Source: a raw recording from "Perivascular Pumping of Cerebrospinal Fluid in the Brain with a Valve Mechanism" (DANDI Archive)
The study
The authors imaged penetrating branches of the middle cerebral artery in living mice by two-photon microscopy, at 0 and 100 µm depth, to ask how arterial wall motion could move cerebrospinal fluid along the spaces around these vessels. Air puffs to the whiskers were used to study functional hyperemia, the blood-flow response to neural activity.

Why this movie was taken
It is one of many similar recordings, not picked for what it shows, and may be uneventful. It shows the 0 µm plane in a female C57BL/6JRj mouse, 92 days old. FITC dye in the blood makes vessel lumens bright, so their width reports vessel diameter; the vessel wall and surrounding fluid are not labelled. Single grayscale panel: the round profile near the centre is the penetrating artery in cross-section, with other vessels around it. Baseline 0-30 s, air puffs 30-60 s (protocol timing), no stimulus 60-89 s. Each of 178 frames averages 57 raw frames (about 0.5 s), so heartbeat pulsation is not resolved. Fixed contrast, gamma 0.8, enlarged 3x; no motion or bleaching correction. Comb-like edges are a scan artefact. Scale not recorded; the picture may be rotated or mirrored.

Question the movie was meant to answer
Does the diameter of the artery at this depth change during or after whisker stimulation, and if so, how and when?

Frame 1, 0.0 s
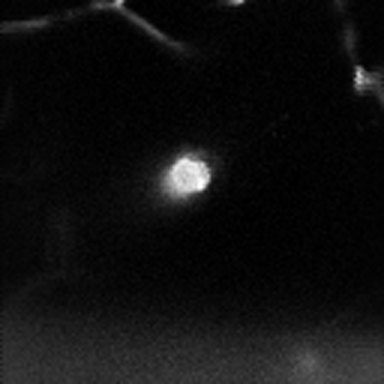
A penetrating artery carries blood from the middle cerebral artery's surface network down into the cortex, and here it is caught in cross-section where it begins its dive. FITC in the plasma fills its compact, round lumen. The smooth muscle ringing that lumen, the fluid-filled space outside it and the surrounding neurons and astrocytes are all unlabelled and appear dark. Thin neighbouring branches, probably capillaries or small surface vessels, run nearby. The softer glow on one flank of the artery may be lumen slanting out of the focal plane, so the sharp core is the safer guide to diameter.

In such arteries, smooth muscle holds a partial contraction, or tone, that sets resistance to flow. Work elsewhere shows that active neurons, with help from astrocytes and endothelium, relax this muscle within about a second or two, widening the vessel; tone then returns over several seconds. Whisker puffs from 30 s will test that response, provided this artery feeds responsive cortex. A moving wall could also displace fluid in the space around it.

The artery is now at baseline, open and well filled with dye. One frame cannot tell whether its tone is steady, since resting arteries commonly fluctuate slowly through vasomotion.

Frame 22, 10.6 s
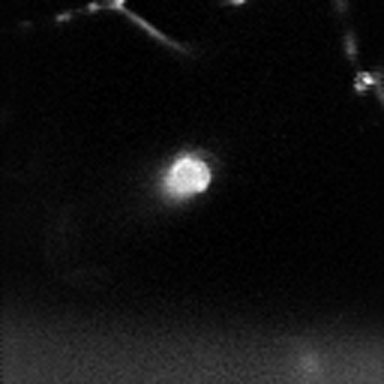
Blood is coming to rest in one arm of the nearby fork. Beads of dyed plasma, separated by dark gaps, slide along it away from the fork during the first two seconds, slow down, and stand still by about 4 s, while the continuous plasma column ahead of them moves out of its far end. Red cells exclude FITC, and moving cells blur into a smooth line during each half-second average, so fixed gaps mean that packed cells have stopped. The sister arm stays smooth and joined to the fork, arguing against a general focus shift. The vessel near the edge also shows grains that rearrange early and then persist, probably slow cells. Brief capillary stalls occur in healthy mouse cortex, most of them under 8 s (PMC10495839); a lodged leukocyte is one possible cause, but none is visible here.

The penetrating artery holds its place without any abrupt change. Its lumen widens slowly by about 4% over the first ten seconds, too little to see easily by eye. This could be vasomotion or a slow shift of the plane along the slanting lumen, and it shows how much the resting width can wander before any puff.

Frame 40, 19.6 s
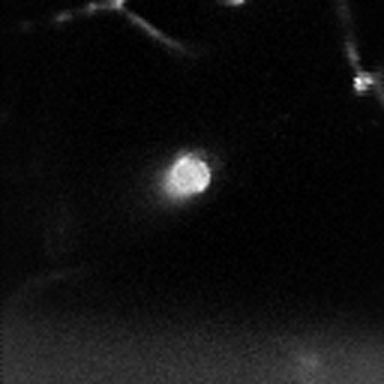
Blood in the edge vessel creeps forward and then stalls again. Between about 9.5 and 13 s a bead of plasma moves down its feeding segment toward the bend, and the bend darkens as red cells move into it; the pattern then stays nearly fixed until movement resumes at about 19.6 s. In the beaded arm of the fork, the plasma beads and dark gaps hold the same places throughout, so flow there remains stopped. The two vessels therefore do not move together during this step.

From about 18.6 s, signal at the mouth of the sister arm begins to fall and a dark patch appears farther along it, so cells are probably moving slowly into that arm too.

The penetrating artery keeps its place, and its lumen loses only about 1% in width after the small rise near 10 s, so the smooth muscle has neither relaxed nor constricted strongly.

A very faint, curved vessel beyond the artery was present in the first seconds, fades from about 9 to 16 s and then returns. Coming and going like this is most simply a slight focus shift, so it is not evidence of a new or widened vessel.

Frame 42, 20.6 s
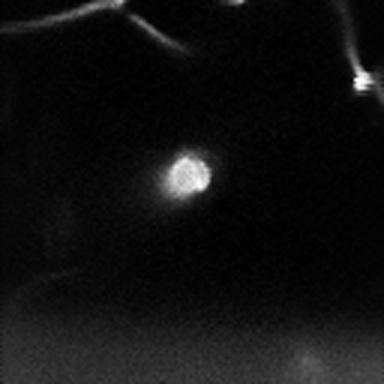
Flow has probably restarted in both stalled vessels, almost together and about ten seconds before the puffs. By 20.1 s, the beaded arm of the fork is a continuous line of dyed plasma out to its far end. In the same half-second, the grains in the vessel near the edge merge into smooth signal continuous with its feeding segment. Both stay that way at 20.6 s, as expected if red cells are again moving fast enough to blur within each average.

The sister arm changes the other way. Its mouth darkens, so that the arm is coming apart from the fork just as its partner clears. Cells that exclude the dye have probably packed into that mouth. One guess is that a cell which had held up the first arm shifted at the branch point into the second, but no cell is labelled.

The shared timing across two vessels makes a separate lodged leukocyte in each less likely. They may share a segment, or a brief change in driving pressure may have moved both, though any connection is out of view. The penetrating artery keeps about the same lumen width, so dilation here did not accompany the restart.

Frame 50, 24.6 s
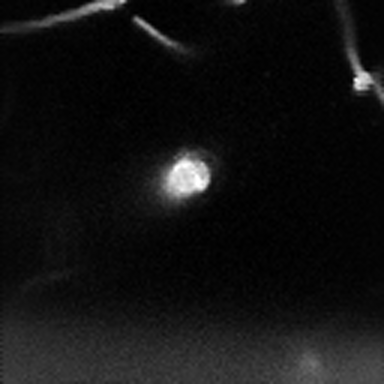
One arm of the fork keeps flowing while the other has become cut off. The once-beaded arm stays a smooth line of dyed plasma that remains joined to the fork, so its restart has lasted at least four seconds. In the sister arm, the dark gap at the mouth becomes complete by 21.1 s, refills slightly at 21.6 s and then stays nearly as dark as the tissue, about 0.4 artery widths long. Red cells or a leukocyte probably plug it. The plasma beyond the gap looks smooth, but a plugged column without red cells would look smooth too, so this does not show flow.

By 24.1-24.6 s both arms sharpen, the edge vessel's bend dims and its onward segment becomes clearer. The faint curved vessel beyond the artery fades and returns. Such mixed, simultaneous changes most likely reflect a slight tilt or depth shift of the tissue. The gap opened before this shift, so focus does not explain it.

The penetrating artery's sharp core stays about the same width. Its upper rim softens slightly, too little to call constriction, so smooth muscle tone looks steady about five seconds before the puffs.

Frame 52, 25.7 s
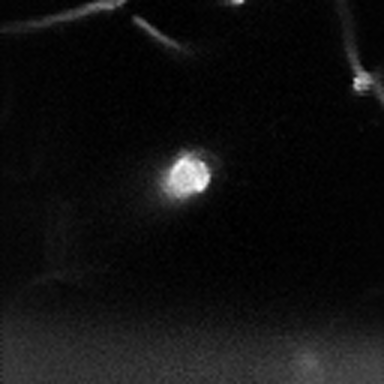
The penetrating artery is still holding its tone, with no clear change in the width of its sharp core about four seconds before the puffs. The smooth muscle has therefore neither relaxed nor contracted enough to see.

The tissue around it has probably kept shifting slightly in depth or tilt. By 25.7 s both segments of the edge vessel and both arms of the fork have dimmed, while a vessel fragment near the fork brightens and the faint vessel beyond the artery looks broader and more diffuse. A fall in plasma dye would dim them all, and slower flow in one branch would not reach the others. Small brain movements, perhaps from the mouse shifting posture, could do this, but the cause is not visible.

The edge vessel's bend looks patchier again, so its red cells may be slowing, but the comb artefact and focus shift make this uncertain. The once-beaded arm stays smooth and joined to the fork, with no sign of a renewed stall. The sister arm remains cut off by its dark mouth, so its own flow is probably still blocked or very slow.

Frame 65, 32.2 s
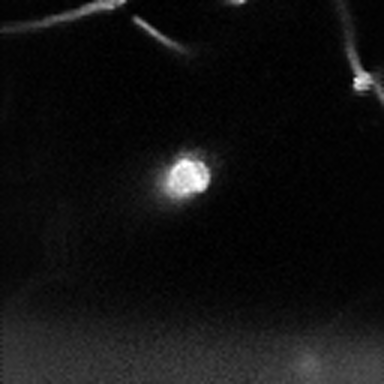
The penetrating artery has not visibly dilated about two seconds into the scheduled puffs. Its sharp core keeps the same side-to-side width from 25.7 s through 32.2 s, so baseline tone stayed steady up to the stimulus and has not clearly relaxed since. In other work, arterioles in responsive cortex often begin widening within this time but may take several seconds to peak, so a late or small response is still possible.

At 32.2 s the core's upper rim softens and looks slightly lower, while both fork arms and both segments of the edge vessel become brighter and sharper and the faint vessel beyond the artery fades. The rim and fork arms changed together in the same way near 24.6 s, before any puff. The tissue has therefore probably moved back toward that depth or tilt, and the softer rim should not be read as constriction. The once-beaded arm remains a smooth line, with no sign that it has stalled again. The sister arm's mouth stays dark through these shifts, as a lodged plug would.

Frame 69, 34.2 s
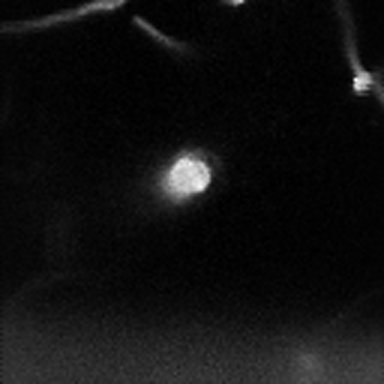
The penetrating artery still shows no clear dilation about four seconds into the scheduled puffs. Its sharp core keeps nearly the same width and position from 32.2 to 34.2 s, so the smooth muscle has not relaxed enough to see. Many responsive arterioles in other studies would be widening by now, so any response here is small, delayed or absent; a change of a few percent could escape the eye.

The core dims slightly by 34.2 s and the soft glow along its upper rim becomes a little clearer, but the core's boundary does not move outward with it. Over the same interval both fork arms fade, the cut-off sister arm most of all at its far end, both segments of the edge vessel dim, and the faint curved vessel beyond the artery partly returns. This pattern again favours a slight depth or tilt shift over slower flow or vessel widening. The mouse may be moving in response to the puffs, but similar shifts occurred before them.

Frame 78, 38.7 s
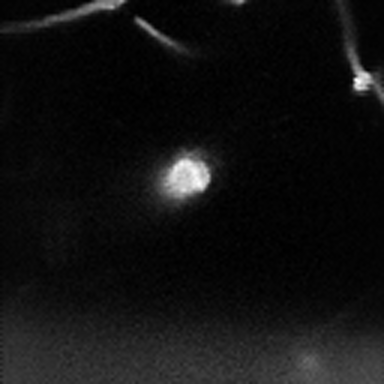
The penetrating artery still shows no convincing dilation almost nine seconds into the scheduled puffs. By 36.2 s, and again at 38.7 s, its lumen looks slightly fuller on the softly glowing flank. The opposite wall stays put, though, and the upper rim softens rather than moving outward. If the smooth muscle had relaxed around the whole ring, the sharp core should have widened more evenly. A small or one-sided widening cannot be excluded by eye.

More likely, the tissue has drifted back toward its depth or tilt at 32.2 s, bringing more of the slanting lumen into focus. Over the same seconds the sister arm sharpens along its far end, the once-beaded arm and both segments of the edge vessel brighten, and the faint curved vessel beyond the artery fades. The once-beaded arm stays a smooth line, so nothing suggests a renewed stall there. The sister arm remains cut off at its mouth, so its smooth line does not prove flow.

In other work, many responsive arterioles are clearly wider by this time, so a strong response at this depth now looks less likely.

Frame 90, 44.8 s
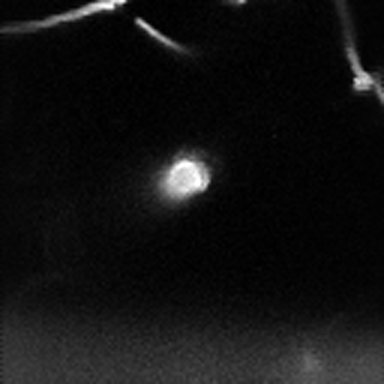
The penetrating artery still shows no sustained dilation almost 15 seconds into the scheduled puffs. Its side edges stay in nearly the same place from 38.7 to 44.8 s, so smooth muscle tone has not visibly changed. The fuller look on the glowing flank has not grown into an even widening. A change of a few percent could still escape the eye.

At 41.8 s, and again at 44.8 s, the flank opposite the glow dims into a crescent beside the brighter core and the upper rim softens, and both fork arms brighten at the same two moments. This suggests brief tissue shifts in depth or tilt, perhaps from movement of the mouse, rather than constriction of one side.

The cut-off sister arm changes for a moment. At 44.3 s plasma bridges its dark mouth in a single half-second average, and by 44.8 s the gap is closed off again. The plug probably loosened or let a pulse of plasma through before lodging again. Earlier focus shifts did not fill the gap in this way. The once-beaded arm stays smooth, with no sign of a renewed stall.

At 44.8 s the core's edge is brighter than its centre, possibly because red cells crowd toward midstream and leave plasma along the wall.

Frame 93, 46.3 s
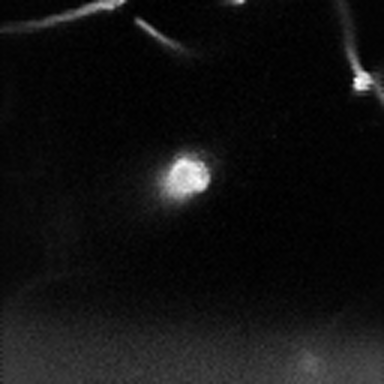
The penetrating artery still shows no convincing dilation about 16 seconds into the scheduled puffs, so its smooth muscle has kept its tone as far as the eye can tell. By 46.3 s the dim crescent opposite the glowing flank has filled in and the core's upper rim looks slightly higher, but the lumen's outer side edges stay put. An artery relaxing around its whole ring should have pushed those edges outward too.

The tissue has more likely shifted slightly in depth or tilt again: both fork arms and both straight segments of the edge vessel dim by 46.3 s, while the faint curved vessel beyond the artery returns. The edge vessel's bend brightens earlier, by 45.3 s, so plasma replacing red cells there may contribute. The once-beaded arm stays a smooth line, with no sign of a stall, while the sister arm's mouth remains dark after its momentary refilling.

The artery's bright rim has also become patchier with this shift, which weakens my suggestion that it marked plasma around midstream red cells.

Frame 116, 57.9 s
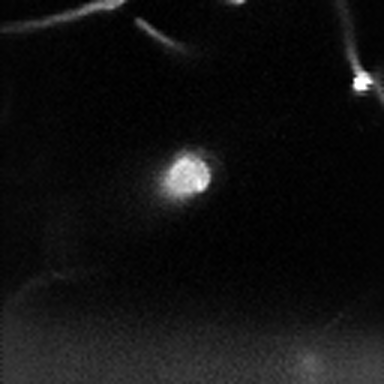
The penetrating artery swells slightly late in the puff period and settles again. Measured across its lumen, it widens by about 3% between 47 and 51 s, including across the side edges, and is back within about 1% of its baseline width by 58 s. This could be a weak, late relaxation of smooth muscle, but the resting artery widened almost as much over the first ten seconds, and the tissue was shifting. It therefore cannot be separated from vasomotion or drift. A sustained, strong response to the puffs at this depth is now unlikely.

The edge vessel's bend stays patchy until 55.8 s, then fills with bright signal within half a second, at 56.3 s, and stays bright to 57.9 s. Neither its straight segments nor the fork arms brighten at that moment, so a focus shift does not explain the step. Plasma has probably replaced red cells trapped in the bend; nothing shows that the puffs or the artery caused it.

Afterwards the faint curved vessel beyond the artery strengthens as the straight segments and fork arms dim, as in earlier depth or tilt shifts. The once-beaded arm stays smooth, and the sister arm remains cut off at its mouth.

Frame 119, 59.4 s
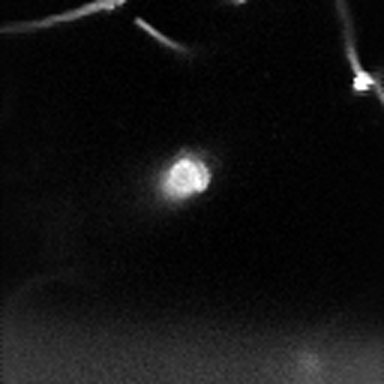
The penetrating artery reaches the end of the scheduled puff period with its tone visibly unchanged. Its lumen keeps nearly the same side-to-side width through 59.4 s, about 2% narrower than at 57.9 s and no narrower than at baseline, so the smooth muscle shows no clear relaxation or constriction.

Inside that outline, a brighter ring forms step by step, with a crescent set off on the flank opposite the glow, while the upper rim softens. Both fork arms and the edge vessel's straight segments brighten and sharpen over the same 1.5 s, and the faint curved vessel fades. The tissue has therefore probably moved back toward the depth or tilt of 44.8 s, when the artery looked much the same. The ring's return with that shift suggests it depends on where the plane cuts the slanting lumen, though red cell streaming there could still contribute.

The edge vessel's bend stays bright despite the reversal, which favours plasma having replaced red cells there, although part of its signal is saturated.

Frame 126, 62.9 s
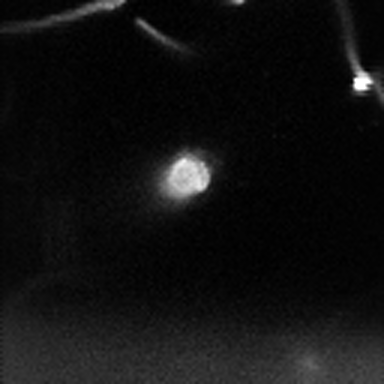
The penetrating artery shows no visible change in tone in the first three seconds after the scheduled puffs. Its lumen keeps nearly the same side edges from 59.4 to 62.9 s, so there is no late widening so far. Nor does it narrow, as it would if smooth muscle were still regaining tone after a dilation; the small swelling near 50 s had already subsided. A change of a few percent would still be hard to see.

Inside the lumen, the crescent gradually merges with the core and the signal evens out. Meanwhile both fork arms and the edge vessel's straight segments dim, and the fragment near the fork brightens slightly. The tissue is therefore probably drifting in depth or tilt again, which supports the view that the ring and crescent depend on where the plane cuts the artery.

The edge vessel's bend stays bright except where it meets its feeding segment, and the once-beaded arm remains smooth, so neither shows a renewed stall. The sister arm's mouth stays dark, so that arm is probably still plugged.

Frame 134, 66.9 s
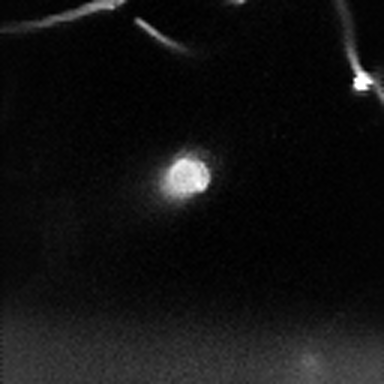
The penetrating artery still shows no visible change in tone almost seven seconds after the scheduled puffs. Its lumen keeps nearly the same side edges from 62.9 to 66.9 s, with only small changes in texture and at the softer upper rim. There is no narrowing that would mark smooth muscle regaining tone after a large dilation, and the small swelling near 50 s was over before the puffs ended. This fits a response that was absent or no larger than the resting fluctuation, although a change of a few percent would escape the eye.

The tissue is probably still moving slightly in depth or tilt. The faint curved vessel beyond the artery weakens, partly returns at 65.4 s, then fades by 66.9 s, as both fork arms and the edge vessel's straight segments brighten. The dim junction at the edge vessel's bend fills in too, so its earlier dimness probably reflected focus rather than packed red cells. The once-beaded arm remains smooth, with no sign of a stall, and the sister arm stays cut off from the fork.

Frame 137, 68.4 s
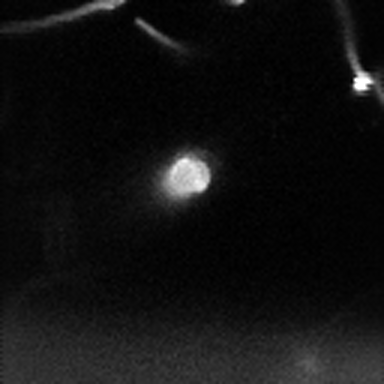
The penetrating artery still shows no visible change in tone more than eight seconds after the scheduled puffs. Its lumen keeps nearly the same side edges from 66.9 to 68.4 s, and only its inner texture and softer upper rim vary slightly. The smooth muscle therefore shows neither a late relaxation nor a recovery from an earlier one, though a change of a few percent would be missed.

The tissue has probably shifted back in depth or tilt. From 67.9 s the edge vessel's straight segments and its junction with the bend dim together, while both fork arms fade, the sister arm most of all at its far end. By 68.4 s the fragment near the fork is brighter and the faint curved vessel beyond the artery is slightly clearer. The junction's second dimming in step with the other vessels supports focus rather than packed red cells. The once-beaded arm remains smooth, with no sign of a stall. The sister arm's dark mouth persists through this shift as well, as expected of a lodged plug.

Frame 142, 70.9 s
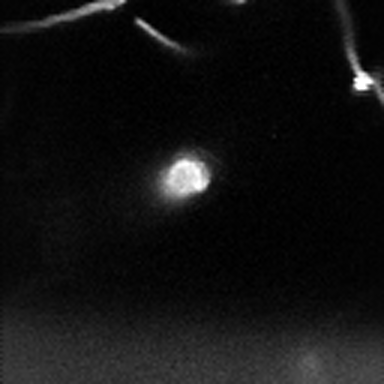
The penetrating artery keeps its tone almost 11 seconds after the scheduled puffs. Its lumen's side edges stay in nearly the same place from 68.4 to 70.9 s, so there is still no sign of late smooth muscle relaxation, or of narrowing after a missed dilation. A change of a few percent would again escape the eye.

The tissue has probably moved back toward the depth or tilt seen at 59.4 s. Both fork arms brighten and sharpen from about 69.9 s and most clearly by 70.9 s, when the edge vessel's straight segments and junction are brighter, the fragment near the fork is dimmer and the faint curved vessel has faded. The artery's upper rim softens and looks slightly lower as its bright ring becomes clearer. The ring's return with this pattern again ties it to where the plane cuts the slanting lumen, so the lower rim should not be read as constriction. The once-beaded arm remains smooth, with no sign of a stall, while the sister arm sharpens without its dark mouth refilling.

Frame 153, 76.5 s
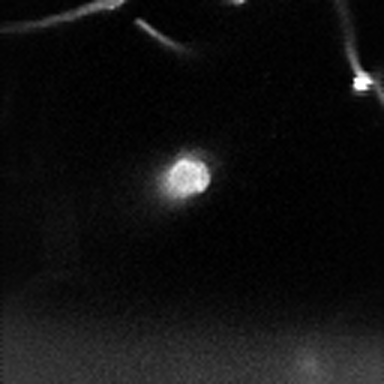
The penetrating artery still holds its tone more than 16 seconds after the scheduled puffs. Its lumen's side edges stay in nearly the same place from 70.9 to 76.5 s, and only the inner ring and crescent vary in texture. Delayed smooth muscle relaxation is therefore increasingly unlikely, although a change of a few percent would still be missed.

The tissue has probably made another brief excursion in depth or tilt. The faint curved vessel beyond the artery emerges by 72.9 s, is clearest at 73.4 s and largely fades by 75.5 s, while both fork arms dim and then recover. A vessel newly filling with plasma would be less likely to come and go in step with the fork arms, so this again favours focus. By 76.5 s the fork arms and the edge vessel's straight segments are dimmer again, suggesting another small shift.

The once-beaded arm stays smooth and the edge vessel's bend stays bright, so neither shows a renewed stall. The sister arm is still cut off by the dark gap at its mouth.

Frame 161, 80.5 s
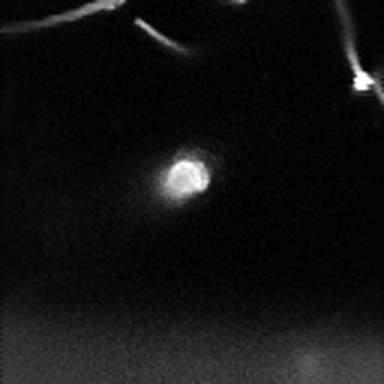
The penetrating artery still holds its tone more than 20 seconds after the scheduled puffs. Its lumen's side edges stay in nearly the same place from 76.5 to 80.5 s, so the smooth muscle shows no late relaxation or constriction. With under ten seconds of recording left, a delayed response to the puffs is now very unlikely to appear, though a change of a few percent would still be missed.

The tissue has probably made another small excursion in depth or tilt. The faint curved vessel beyond the artery is clearest at 79.0 s and fades by 80.0 s, just as both fork arms brighten and sharpen. By 80.5 s the edge vessel's straight segments and its junction with the bend are brighter too, and the artery shows its inner ring and crescent beneath a softer upper rim. This repeats the state at 59.4 and 70.9 s, so the rim again gives no evidence of constriction. The once-beaded arm stays smooth, with no sign of a stall, and the sister arm's mouth stays dark.

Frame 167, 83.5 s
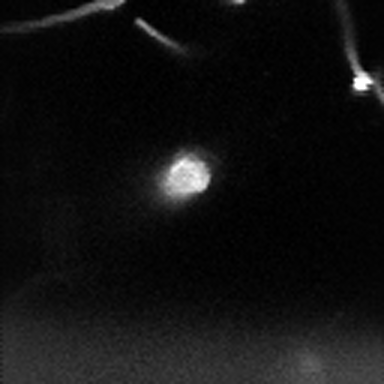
The penetrating artery keeps its tone more than 23 seconds after the scheduled puffs. Its lumen's side edges stay in nearly the same place from 80.5 to 83.5 s, so the smooth muscle has neither relaxed nor constricted visibly. With under six seconds left, the recording shows no delayed response, within the few-percent limit of judging by eye.

The tissue has probably made another brief excursion in depth or tilt. The faint curved vessel beyond the artery emerges by 81.5 s, is clearest at 82.0-82.5 s and largely fades by 83.5 s. By then the artery's crescent has merged into a more even lumen with a slightly higher upper rim, while both fork arms, the edge vessel's straight segments and its junction with the bend are dimmer. Here those vessels stay dim although the faint vessel has faded, so the motion probably mixes tilt with depth rather than retracing one path. The once-beaded arm remains smooth, with no sign of a stall, and the sister arm remains cut off from the fork.

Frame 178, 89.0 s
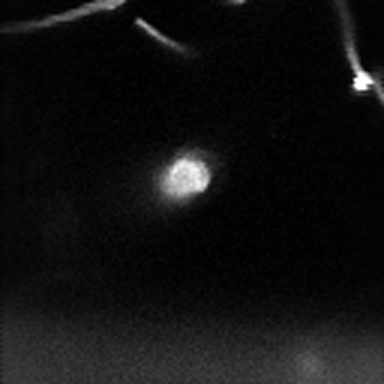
The penetrating artery ends the recording with its tone visibly unchanged, 29 seconds after the scheduled puffs. Its lumen's side edges stay in nearly the same place from 83.5 to 89.0 s. By 89.0 s the upper rim is softer and slightly lower, while the junction at the edge vessel's bend is brighter and the faint curved vessel has faded. These changes again fit a small depth or tilt shift rather than constriction.

The smooth muscle at this depth showed no large relaxation during or after the puffs. Its width wandered by only a few percent, including a swelling of about 3% near 51 s that barely exceeds the resting fluctuation. The artery may supply cortex the puffs did not engage, or its response may be no larger than that; repeated trials could separate these. Any slow wall movement available to displace surrounding fluid was therefore small here, while heartbeat-driven movement is averaged away.

The clearest changes in flow were in the small vessels. The beaded arm and edge vessel probably restarted near 20 s, before any puff. As this happened, the sister arm was cut off at its mouth, and it ends the recording still separated, apart from a momentary refilling at 44.3 s.

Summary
A penetrating artery carries blood from the cortical surface inward, and smooth muscle tone in its wall sets the lumen width. In other work, neural activity often relaxes this muscle within seconds; none of its cells are labelled here, so FITC-filled lumen is the only readout.

The artery kept its width within a few percent through baseline (0-30 s), scheduled puffs (30-60 s) and recovery (to 89 s). Its softer rim, inner ring and crescent varied, mostly alongside changes in neighbouring vessels that suggest small depth or tilt shifts.

The small vessels were less steady. In one fork arm, plasma beads slid away from the fork, slowed and stood still by about 4 s; it became smooth at 20.1 s together with the grainy edge vessel, probably as flow restarted, and stayed joined to the fork. The sister arm did the reverse: its mouth darkened from about 18.6 s and was cut off by 21.1 s. It stayed so to the end, except for slight refilling at 21.6 s and a half-second refilling at 44.3 s. The edge vessel's bend filled abruptly at 56.3 s and stayed bright.

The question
The artery showed no large or sustained change in diameter during or after whisker stimulation. It widened by about 3% late in the puffs, peaking near 51 s, and was back near baseline by 58 s. A slow rise of about 4% in the first ten seconds, before any puff, was as large, so this may be vasomotion, drift or a weak late response. In other work too, single-trial whisker responses can be small against resting fluctuations near 0.1 Hz (PMC8270975).

The movie answers partly. Another mouse in this dataset, measured the same way, dilated by about 12% within five seconds of the puffs and again by about 9% near 54 s, so a response of that size would have been detected here. Another recording of this same artery fluctuated by several percent both before and during the puffs. This movie cannot show whether puffs were delivered effectively or whether this artery feeds responsive cortex. Heartbeat motion and the 100 µm plane are not testable here.

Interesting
1. Two small vessels regained smooth signal almost together at 20.1 s, while the sister arm of the fork was closing at its mouth. A cell may have shifted at the branch point from one arm into the other, but this would not by itself explain the edge vessel; a shared segment or pressure change might. Confidence in the timing is high, in the cause low. Fast line scans, a map of their connections and labelled leukocytes could test this.

2. The sister arm's gap, about 0.4 artery widths long, survived every depth shift, so focus alone does not explain it. Packed red cells or a lodged leukocyte probably fill it, and the smooth arm beyond may hold nearly stagnant, cell-poor plasma. In another recording of this field, the same gap fills and reopens and dark packets creep along this arm, which supports moving cells. Confidence is moderate for a plug, low for which cell. Line scans with labelled cells would decide.

3. The edge vessel's bend went from patchy to bright within half a second at 56.3 s, with no matching step in its neighbours. Plasma probably replaced red cells there. It followed the artery's small swelling, but one coincidence does not show cause. Labelled red cells and unsaturated imaging over repeated trials could test this.

